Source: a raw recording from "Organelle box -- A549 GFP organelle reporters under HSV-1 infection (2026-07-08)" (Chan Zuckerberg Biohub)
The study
Live human lung adenocarcinoma A549 cells, each well carrying one GFP-tagged organelle marker, are filmed either uninfected or infected with mCherry-tagged herpes simplex virus 1 (HSV-1) at MOI 3. The collection pairs organelle, label-free, virus and nuclear images through infection.

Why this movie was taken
It is one of 18 uninfected control fields (wells A1, D1) for this marker, to compare with 32 infected fields (wells B1, C1). It was not chosen for what it shows and may be uneventful. Four panels show one field: top left, GFP-SEC61B (endoplasmic reticulum marker), a maximum projection that may not span the whole cell depth; top right, label-free phase, one plane; bottom left, viral mCherry channel, one plane (no virus added here); bottom right, Hoechst (DNA), one plane. Spinning-disk confocal, 0.351 µm per pixel. Only 7 frames, at 0, 3, 6, 9, 12, 15 and 18 h after virus was added to the infected wells; cells can move, divide or detach unseen between frames. Contrast is fixed, fluorescence has gamma 0.7, and the brightest parts can saturate. Bleaching, drift and focus are uncorrected.

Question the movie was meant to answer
Without virus, do the ER marker, cell shape, cell number and nuclei change over 18 h, and if so how?

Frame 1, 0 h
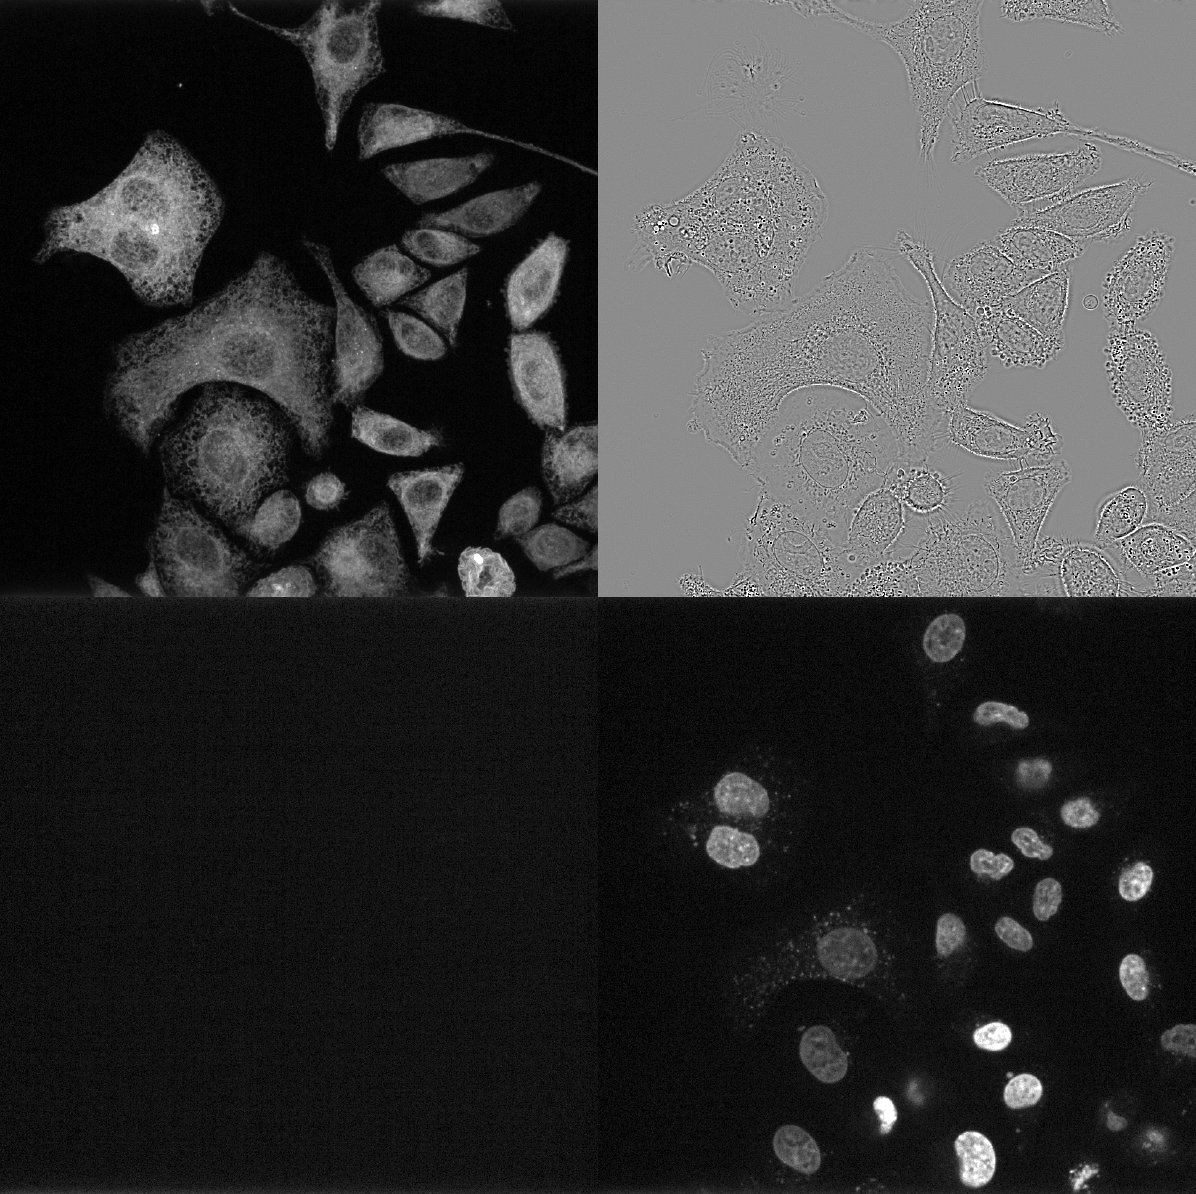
These A549 lung carcinoma cells carry GFP-tagged SEC61B, a small tail-anchored subunit of the Sec61 translocon, the channel through which new secretory and membrane proteins enter the ER. The reporter therefore traces ER membrane, including the nuclear envelope that is continuous with it. This uninfected well asks how much the ER, cell shape, cell number and nuclei change through growth, migration, division and imaging alone, the baseline against which HSV-1 effects must be judged.

The cells start with an intact, mostly interphase-type ER. In broad, flattened cells, SEC61B is dense around the nucleus and opens into a lacy network toward the thin periphery; in compact cells the projection stacks the membranes into a more even signal. Nuclei exclude most of the reporter. Most are smooth ovals by Hoechst, but several in the narrow and clustered cells are bent or lobed, so irregular nuclei are part of the uninfected baseline. The population is subconfluent, with cells covering about 40% of the field, and mixed: spindle-shaped and polygonal cells touch in clusters, one sends out a long process, and a large cell has two nuclei, probably from failed cytokinesis or fusion. Cytoplasmic Hoechst specks in some large cells are probably dye in lysosomes or other vesicles.

One rounded cell at the lower edge is probably in prometaphase or metaphase: its ER forms folded sheets around a reporter-free space holding a bar-like DNA mass with small outlying pieces, and short retraction fibres still anchor it. A dying cell is not excluded from one frame. The viral channel shows no signal above background, as expected.

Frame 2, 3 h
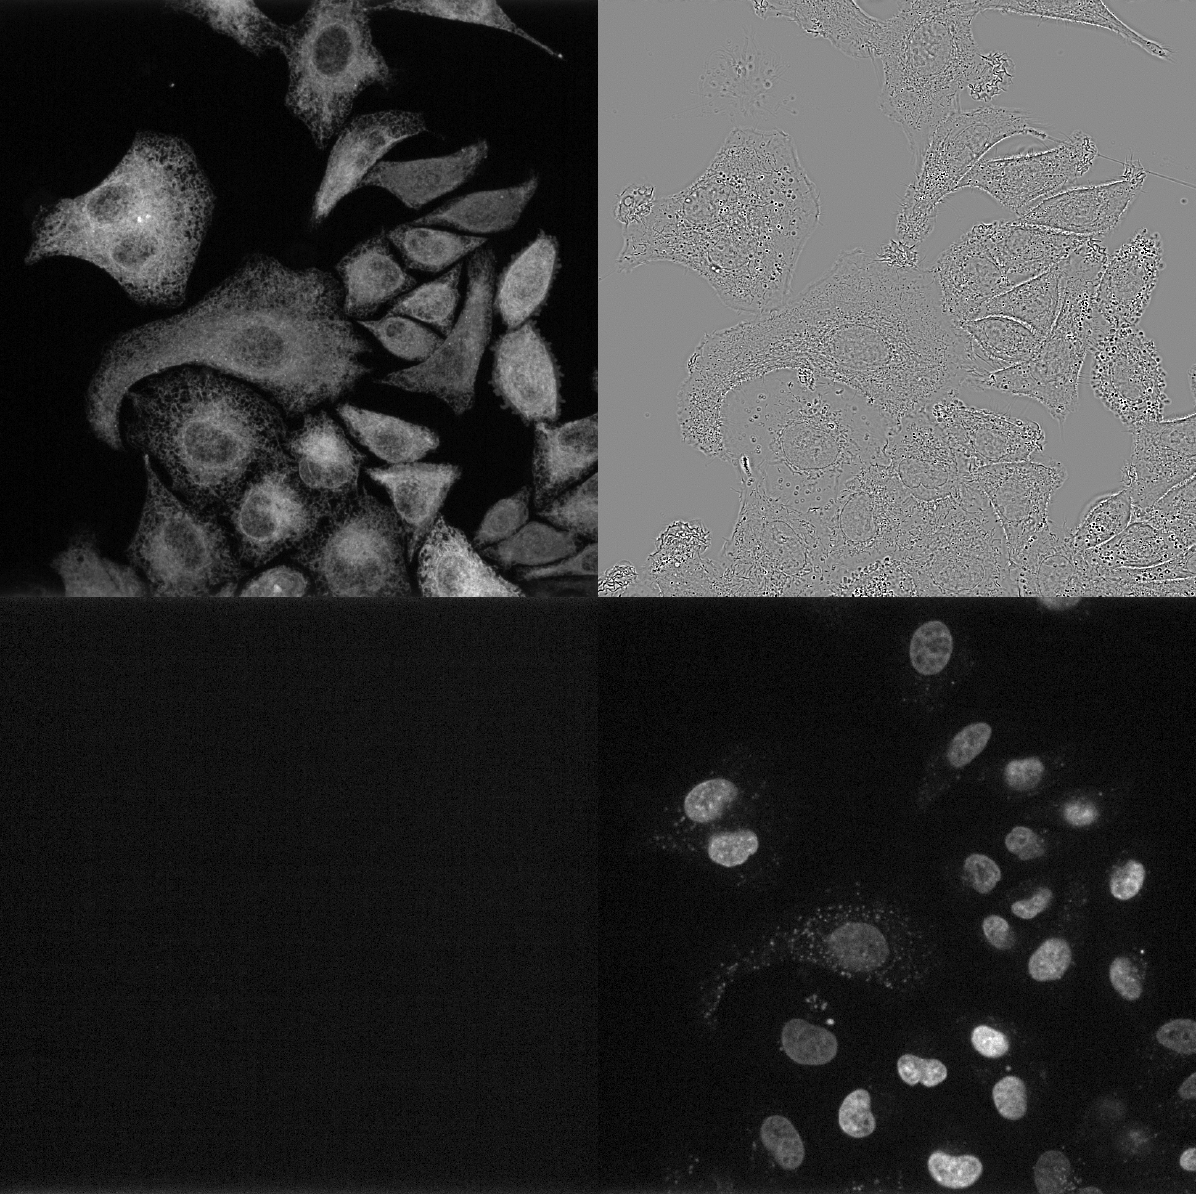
Without virus, the cells are migrating and spreading while keeping an interphase ER. Two compact cells beside the large flat cell have spread. Their SEC61B now resolves into a dense mass against indented or two-lobed nuclei with looser peripheral ER, probably because flattening separates stacked membranes. Their nuclei match in size and total Hoechst signal, which fits sister cells from a recent division better than late attachers, although neither is proved.

At the lower edge, a bright, spread cell with lacy ER and a re-formed interphase nucleus occupies the rounded cell's place, and a second nucleus of similar dim Hoechst lies against it, cut by the field edge. These are probably the rounded cell's two daughters, so it left mitosis and flattened within three hours; the division itself was not captured.

The cell with the long process has apparently retracted it and turned, leaving a faint phase thread that may be a retraction fibre. Its bent nucleus is now a simple oval, a shape change that needed no division. The spindle cell left of the small cluster is gone from its place, and a similar cell now lies on the cluster's other side, probably having migrated there. The large curved cell extends into the vacated space. The binucleate cell keeps both nuclei, and viral signal remains at background.

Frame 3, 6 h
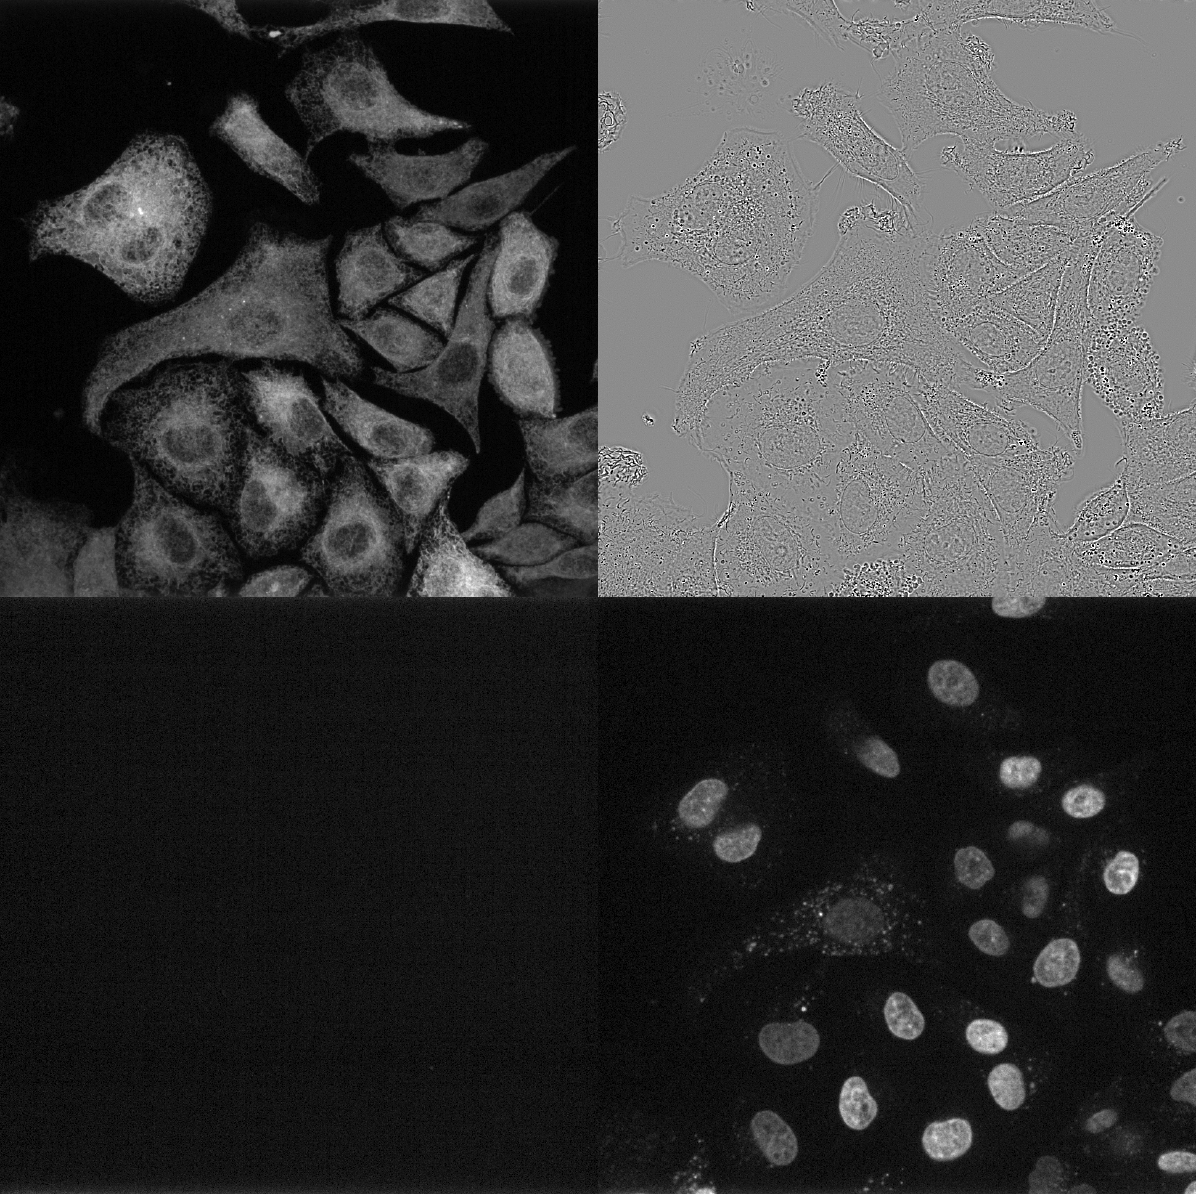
The uninfected cells keep migrating and closing gaps while their ER stays interphase-like. The bright curved cell above the cluster has detached from its neighbours and moved into open space. Its phase-ruffled front and the fine threads near its rear suggest polarised crawling, with protrusion ahead and adhesions released behind. The large curved cell has pushed out a new ruffled lobe while keeping its trailing arm, and the cells below it now pack closely against its concave side. Broad, dim cells have spread or moved in at the lower left.

SEC61B follows these shape changes without obvious fragmentation or collapse: flat cells keep their lacy periphery, and the two recently spread cells keep a dense juxtanuclear mass. The two-lobed nucleus is now a single oval, so its lobing was probably reversible, from mechanical deformation or post-mitotic reshaping, rather than a second nucleus. The binucleate cell is unchanged.

No mitotic figure is evident, and cells crossing the edges make small count changes uninformative. Viral signal remains at background.

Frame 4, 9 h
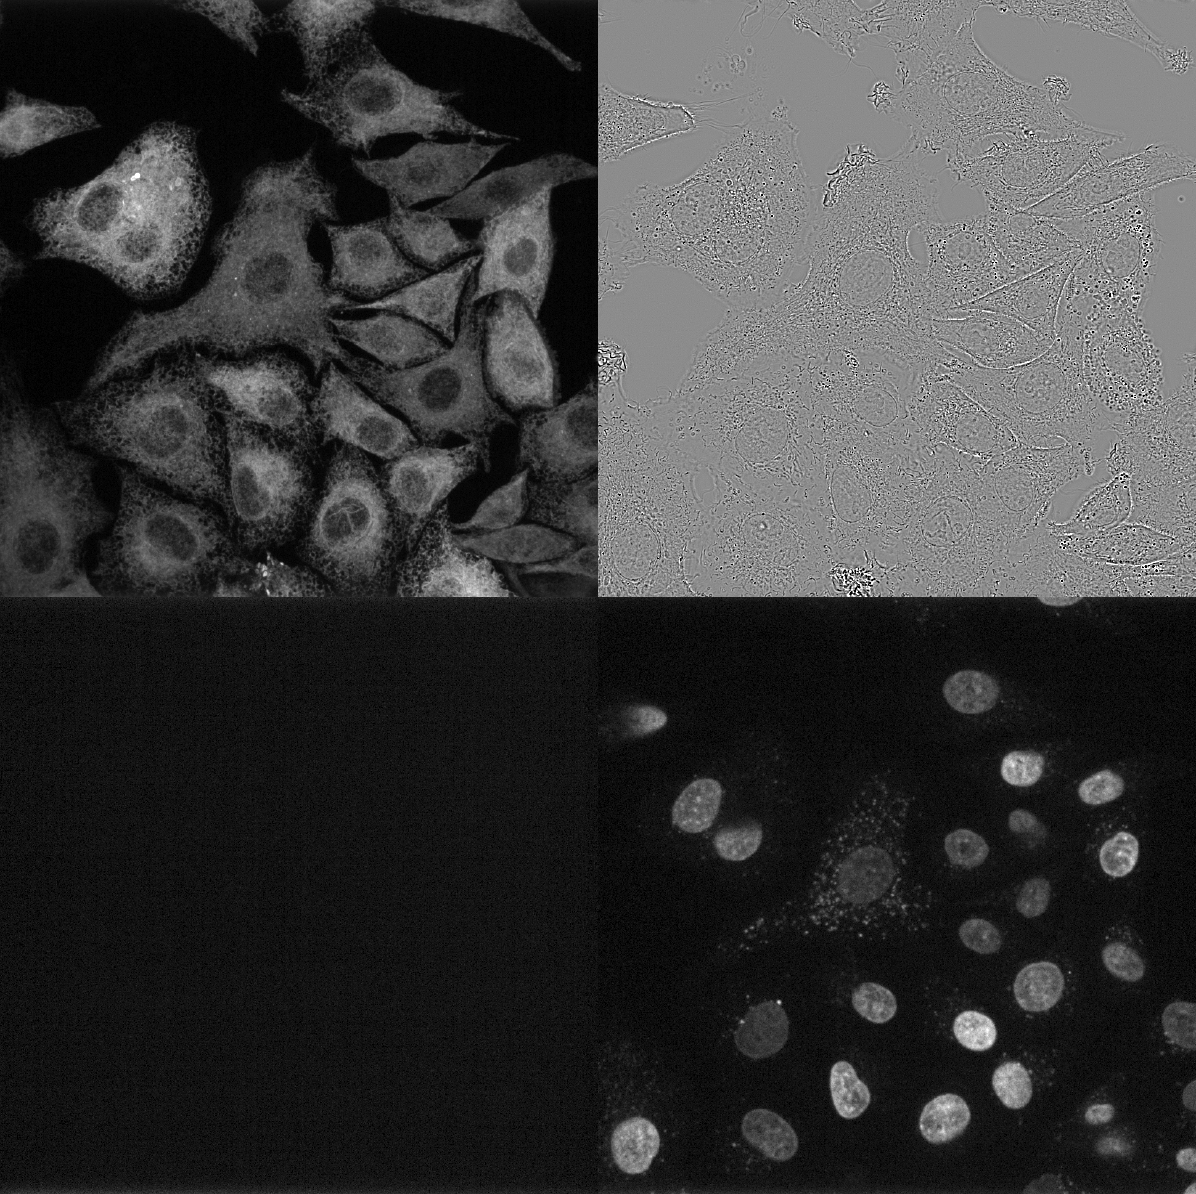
The uninfected cells keep crawling and spreading into gaps, and the ER reshapes with them. The large curved cell has pushed its ruffled lobe further into open space; its nucleus has followed while the trailing arm thinned, consistent with protrusion ahead and contractile pulling of the cell body. The elongated cell beside the small cluster has broadened, closing much of the gap below it. The bright crawling cell has left its place; a cell at the left edge could be that migrant or a neighbour entering the field. A broad, dim cell now brings its nucleus into view at the lower left.

SEC61B stays reticular, with an open peripheral mesh in the binucleate cell, where a few bright spots have enlarged, possibly as local membrane stacks or reporter aggregates. In one lower cell, sharper SEC61B lines cross a single Hoechst-stained nucleus, probably nuclear-envelope folds rather than division. Clumped reporter at the bottom edge could reflect ruffling or blebbing. No mitotic figure or viral signal appears.

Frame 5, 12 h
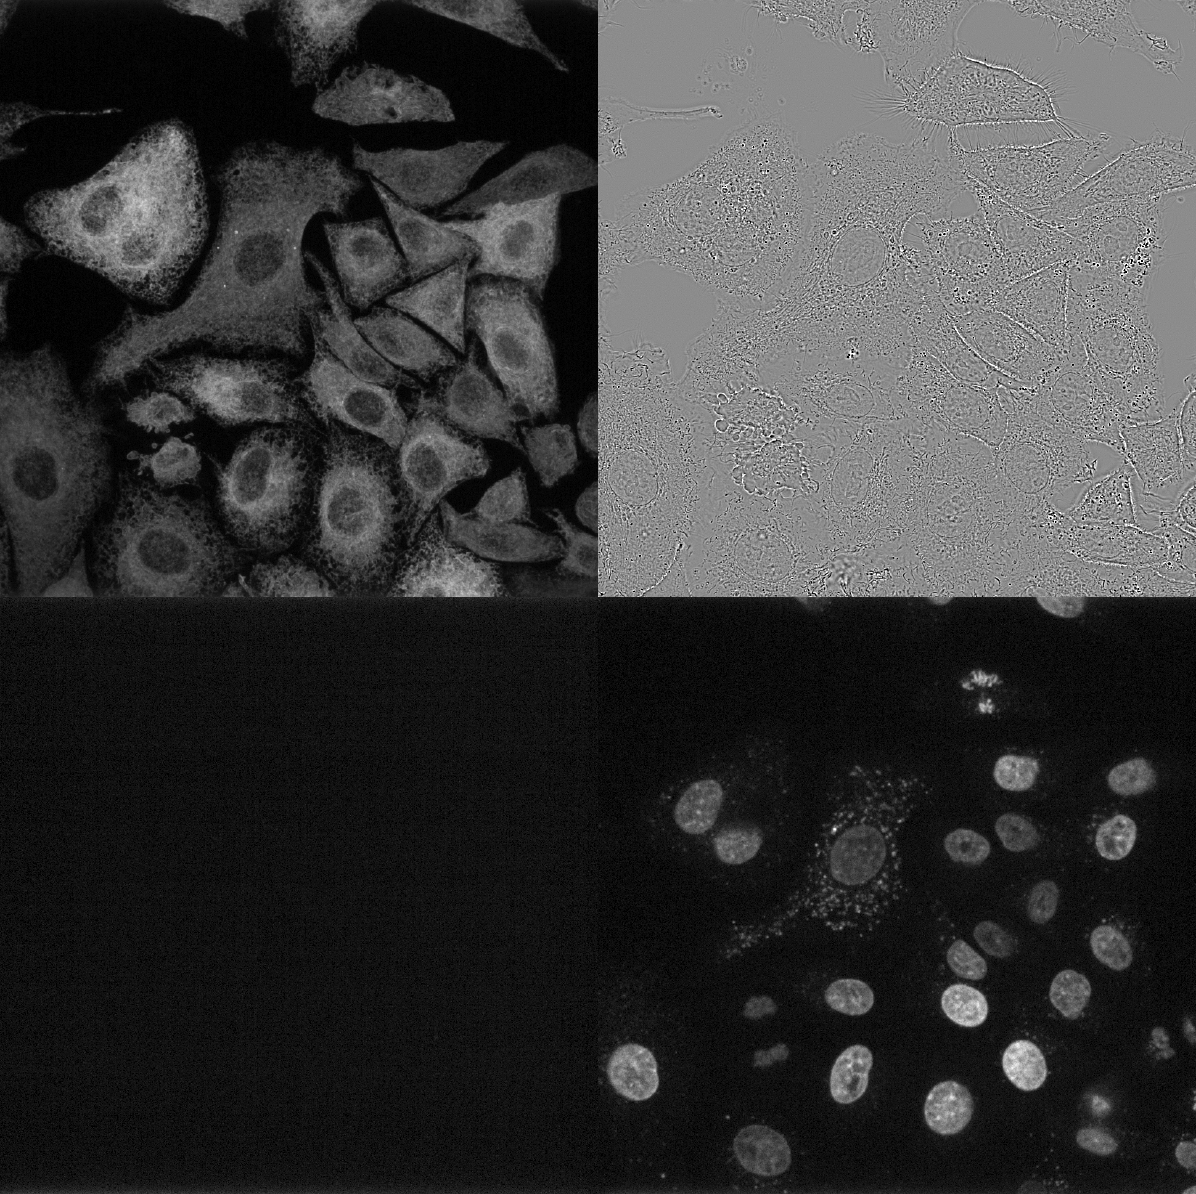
The uninfected population is now visibly dividing. The broad cell below the large curved cell's trailing arm has been replaced by two small, blebbing cells, each holding a compact DNA mass, consistent with late mitosis or cytokinesis. Their SEC61B is concentrated into small bodies, as the ER is shared between daughters. The upper cell has lost its interphase nucleus and condensed its DNA into two unequal clumps. It has drawn in its margins, leaving retraction fibres, while ER surrounds chromosome-sized gaps. It could be in prometaphase, or in anaphase seen obliquely in one Hoechst plane.

Near the right edge, small neighbouring cells with irregular DNA suggest another recent division. Within the cluster, a large nucleus has apparently given way to two smaller ones in separate cells, so a division probably went unseen.

The nuclear SEC61B lines have faded around a still-single nucleus, supporting reversible folds. The binucleate cell's bright spots are gone, which argues against stable aggregates. Interphase cells keep reticular ER, and viral signal stays at background.

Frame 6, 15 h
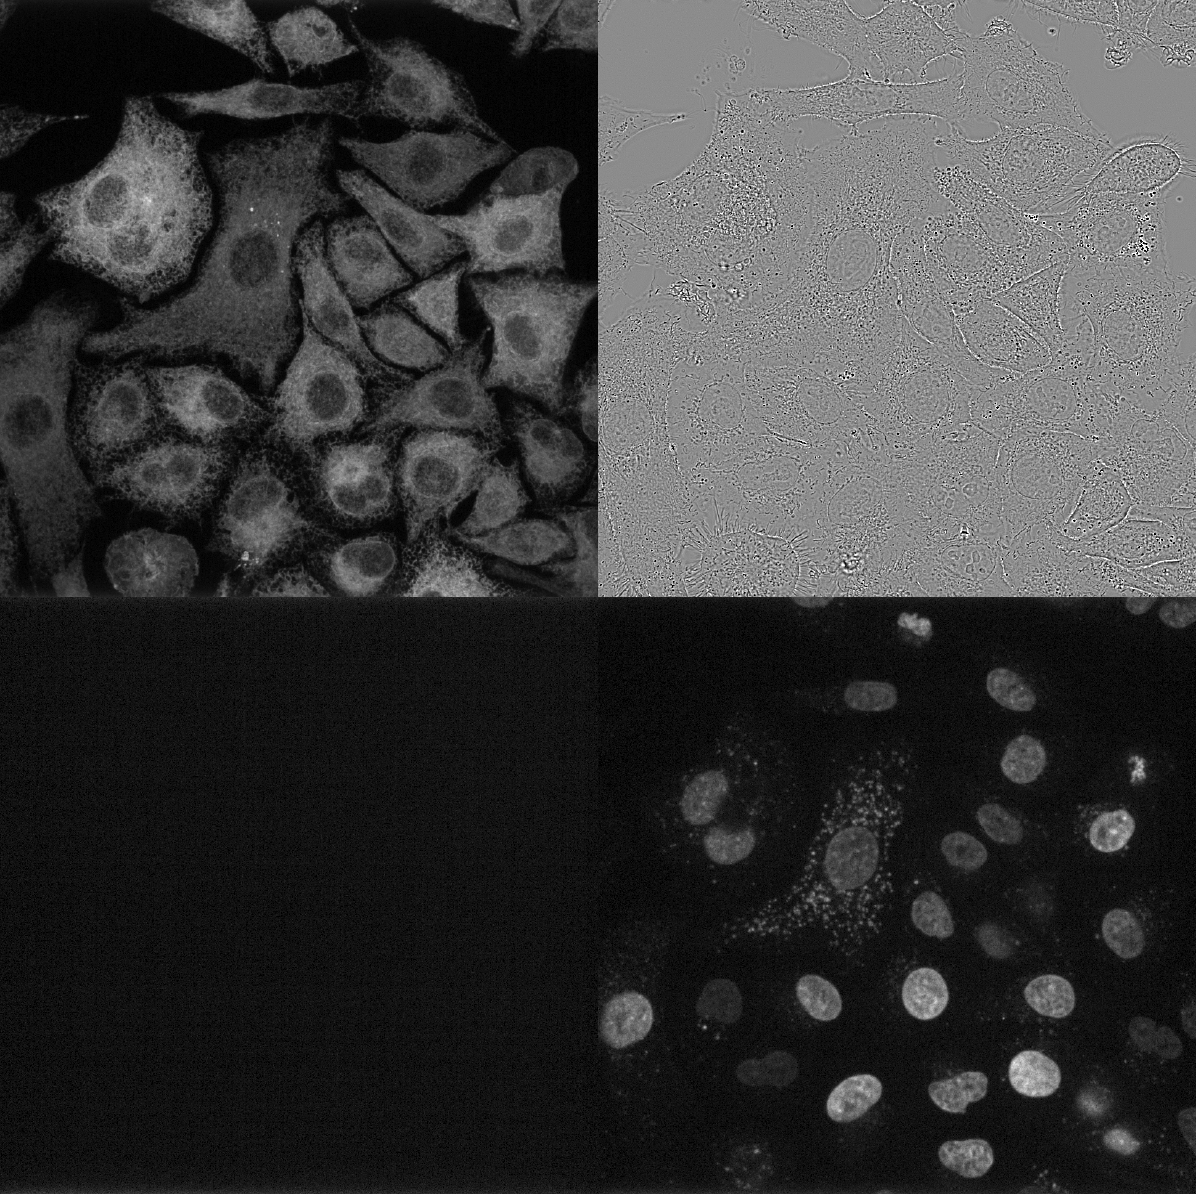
The cells that were dividing have now returned to interphase, and others have divided unseen or are entering mitosis. The two blebbing daughters below the curved cell's arm have flattened within three hours, and each has regained a nucleus excluding SEC61B and a lacy ER. The small cell near the right edge has also spread, supporting a recent division. These re-formed nuclei are irregular, two of them lobed, and dim in Hoechst. Halved DNA contributes, but their apparent mother below the arm was already among the dimmest nuclei, so low dye uptake or retention is probably inherited too.

The lower cell whose nucleus had carried SEC61B lines has probably divided since 12 h. Its single large nucleus is gone, and two smaller, notched nuclei lie at and below its place in separate cells, equal in Hoechst and together carrying about as much as the mother. In each, dense SEC61B lies to one side of the nucleus.

The upper mitotic cell is gone from its place. Two interphase cells flank the site and could be its daughters or migrants.

Beside the cluster, a spread cell has rounded and condensed its nucleus into a bar-like DNA mass, probably a metaphase plate, with SEC61B excluded from it; a cell at the top has condensed DNA too. A broad lower-left cell has rounded, leaving fibres, and its clear nucleus is gone: probably mitosis with chromosomes out of focus, though death is possible.

The binucleate cell keeps both nuclei, interphase ER stays reticular, and viral signal remains at background.

